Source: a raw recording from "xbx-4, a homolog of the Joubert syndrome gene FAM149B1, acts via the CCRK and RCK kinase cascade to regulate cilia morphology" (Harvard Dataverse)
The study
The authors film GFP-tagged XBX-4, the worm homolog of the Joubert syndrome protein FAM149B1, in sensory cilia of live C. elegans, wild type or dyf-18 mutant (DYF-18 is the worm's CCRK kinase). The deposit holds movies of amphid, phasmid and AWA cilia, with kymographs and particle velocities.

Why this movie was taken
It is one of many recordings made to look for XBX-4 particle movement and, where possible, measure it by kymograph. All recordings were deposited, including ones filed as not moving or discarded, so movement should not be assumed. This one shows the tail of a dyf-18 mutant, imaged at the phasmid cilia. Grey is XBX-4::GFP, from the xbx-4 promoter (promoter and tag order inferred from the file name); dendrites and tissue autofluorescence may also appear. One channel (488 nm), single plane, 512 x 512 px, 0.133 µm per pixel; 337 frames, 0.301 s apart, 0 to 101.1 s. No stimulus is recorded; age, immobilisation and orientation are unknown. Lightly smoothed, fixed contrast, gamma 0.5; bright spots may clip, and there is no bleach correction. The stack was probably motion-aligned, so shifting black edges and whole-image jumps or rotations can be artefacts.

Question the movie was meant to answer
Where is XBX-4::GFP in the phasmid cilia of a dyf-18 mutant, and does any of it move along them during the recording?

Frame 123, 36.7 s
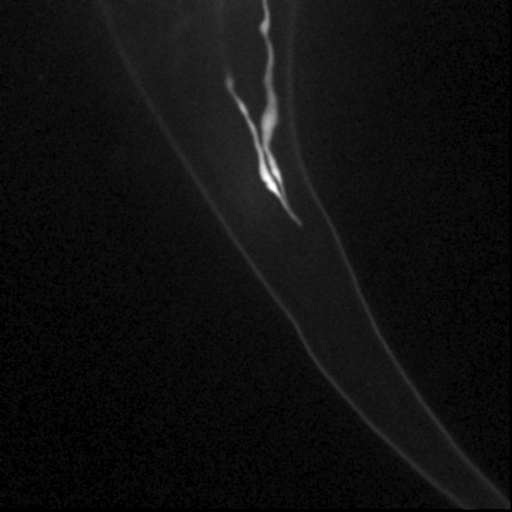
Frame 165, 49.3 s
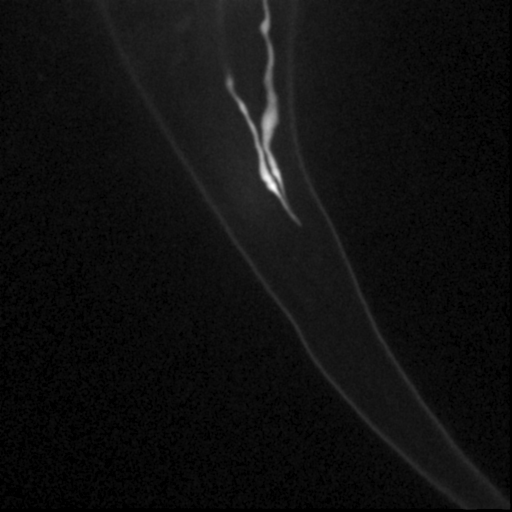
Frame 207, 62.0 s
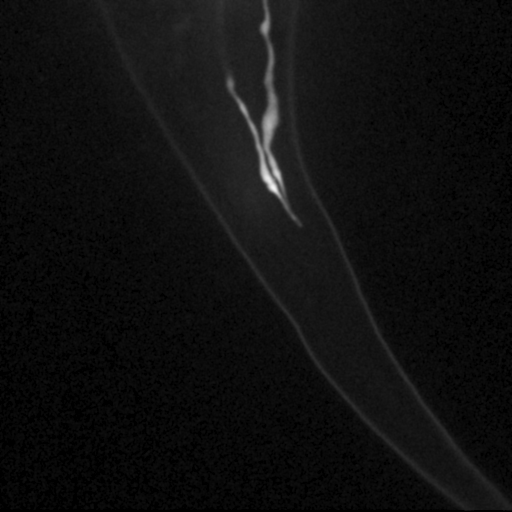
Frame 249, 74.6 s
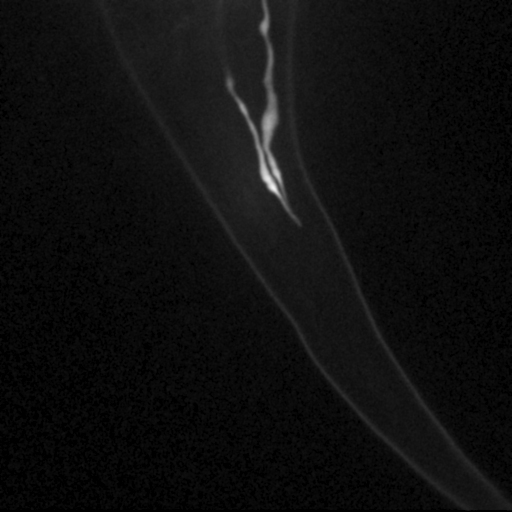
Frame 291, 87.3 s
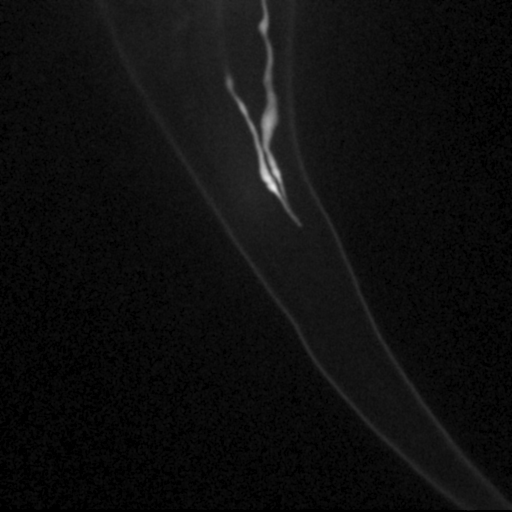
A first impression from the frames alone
Without DYF-18, faint XBX-4 enrichments still move tipward, but at only 0.12 to 0.18 µm/s. Seen, by the time-resolved notes rather than the contact sheets alone: enrichments 4 to 7% above their surroundings travel about 1.5 to 2.3 µm one way at 27-36 s, 48-62 s, 54-70 s, 56-84 s and 80-97 s. Known: wild-type worm IFT runs at about 0.75 µm/s in the middle segment and 1.2 µm/s distally, as cited in the notes. Inference: diffusion does not give repeated one-way runs, so XBX-4 is probably carried. The carrier could be slowed motors, a slow non-IFT carrier, or trains that XBX-4 rides only part of the time. DYF-18 is then not strictly needed for outward travel but may set its speed. Signal is weak and this is one animal.

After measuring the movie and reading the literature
XBX-4 moves slowly outward with or without DYF-18
In one worm lacking the kinase DYF-18, faint clumps of the ciliary protein XBX-4 crept toward the cilium tip at about 0.1 micrometres per second; two of three other such worms and both wild-type worms checked also showed net outward movement, at overlapping speeds, so the slowness cannot be blamed on losing DYF-18.

What is missing comes first: there is no free-GFP cilium, no IFT marker and no unaligned stack, and there are too few worms to compare genotypes. So what carries XBX-4, and whether DYF-18 sets its speed, are untested.

XBX-4 acts upstream of DYF-18, so whether it still travels along cilia without that kinase matters. The first reader saw faint enrichments creeping tipward, and they are there. Kymographs of the thin distal process show bright streaks leaving cilium B's swelling toward the tip. Seven of seven hand-seeded fits ran outward at 0.08-0.16 um/s without backward steps. An unseeded comparison gave 5 to 8 times more outward than inward track power, against 1.0-1.1 in dendrite and swelling, and recovered artificial tracks at their true speeds. Cilium A has mostly the shared process, so it is not independent evidence.

Could processing make this? Residual drift is at most 0.007 um/s, and surrogates with the same symmetric spectrum do not show it. But a sharp focus-like change at 42.1 s, missed by the first reader, precedes five of the seven fits. A sweeping focus front is a live, though minor, rival; two fits and a ratio of 5.1 come before the change. A cruder whole-cilium test was null in cilium A and noisy in dendrites, and the distal windows were chosen after seeing the data.

Other animals narrow the claim. Outward bias appears in five of five other movies, clearly in four; dyf18_160 is weak. Two dyf-18 movies peak at 0.27-0.30 um/s. In two of two wild-type movies the peaks run from 0.08 to 0.40, some broad. None of the three other dyf-18 movies clearly repeats 0.1 um/s. Thus outward travel without DYF-18 is supported in three of four dyf-18 animals, while 'DYF-18 sets the speed' is not shown: the ranges overlap, though both cilia of wild-type movie 196 are faster than movie 171, so a modest effect stays possible. One-way runs imply carriage (inference); slowed kinesin-2, part-time riding on trains, another carrier or a membrane bulge would look alike here.

The deposit's record says XBX-4::GFP velocities were quantified in wild type and dyf-18, so movement in this mutant is evidently part of the source study, but the paper could not be opened. The nearest paper opened, an IFT review (PMC9454703), covers kinase effects on motors and trains, not XBX-4. What is left as possibly new is only the speed, and the authors' own tables may hold it. The next step is those tables, then blind two-colour imaging with an IFT-B protein in many worms.

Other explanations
1) DYF-18 loss slows XBX-4 (first reader; can coexist with the above, ~20%). For: 171 is slow, and both wild-type 196 cilia peak faster, 0.24-0.40. Against: dyf-18 peaks 0.07-0.30 overlap wild type 0.08-0.40 with 4 and 2 animals; no statistical test possible.
2) A focus or tilt front sweeping base to tip after 42 s (~8%). For: the step, slow rotation and distal rebrightening coincide with 5 of 7 tracks. Against: narrow, successive blobs; 2 fits and ratio 5.1 before 42 s; repeats in other animals.
3) Registration or fixed camera pattern (~3%). Against: drift <=0.007 um/s, controls 1.0-1.1. The power-ratio test was not run on unregistered frames; detections there were 12/6 and 4/2, supportive but not decisive.
4) Symmetric diffusion or noise (~2%). Against: surrogate z 4.7-6.7.
5) A moving membrane bulge, or one cilium sliding along the other (~7%). Not excluded in one channel.
Remaining ~15%: transport confined to this setting or another cause not considered.

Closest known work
Nearest opened: PMC9454703 (passages), IFT review. Same: RCK/CCRK loss alters IFT; kinesin-2 speed ~0.5 um/s in C. elegans; cites Burghoorn 2007 and Yi 2018, whose titles report kinase effects on kinesin-2 speed/motility. Differs: motors and trains, not XBX-4. Left over: XBX-4 outward speeds of about 0.1-0.4 um/s in phasmid cilia of both genotypes, which the source probably quantified.
PMC8692433 (source): tried, could not be opened; record only.
PMC1855366 (Burghoorn 2007): could not be opened; title seen in a check.
PMC12086565 (Mul 2025, DYF-5 and train turnaround): could not be opened; cited in PMC12237634 (opened, passages).
PMC9391949 (opened, passages): XBX-4 regulates DYF-18; no XBX-4 movement in the passages.
PMC13126320 (opened, passages): xbx-4 behaviour; no XBX-4 transport in the passages.
PMC11217292 (opened, passages): OSM-3 and DYF-5; no XBX-4 returned.

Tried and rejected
Whole-cilium Fourier asymmetry: null in A, and its dendrite controls reached |z| 2.4-2.9, so it was replaced by distal power ratios; the distal windows were therefore chosen after seeing the data. Automated single tracks gave many short fast events in negative regions (dendrite 10 outward/16 inward; swellings 7/11 and 4/11), so its median speeds (0.62 um/s for main B late) are not used. Wild-type 196 was limited to frames 164-282/283 and 207R to frames 93 on, because of jumps or focus changes. Peak speeds of dyf18_188, dyf18_160, 207L and 207R are uncertain. Processing: averaging across the cilium, log detrending and high-pass filtering are direction-neutral (surrogates, injections and negative regions agree), so they should not create a one-way bias, but high-pass filtering can turn a moving brightness edge into a streak; hence rival 2 stays open. The authors' alignment and 8-bit gamma rendering could not be undone.

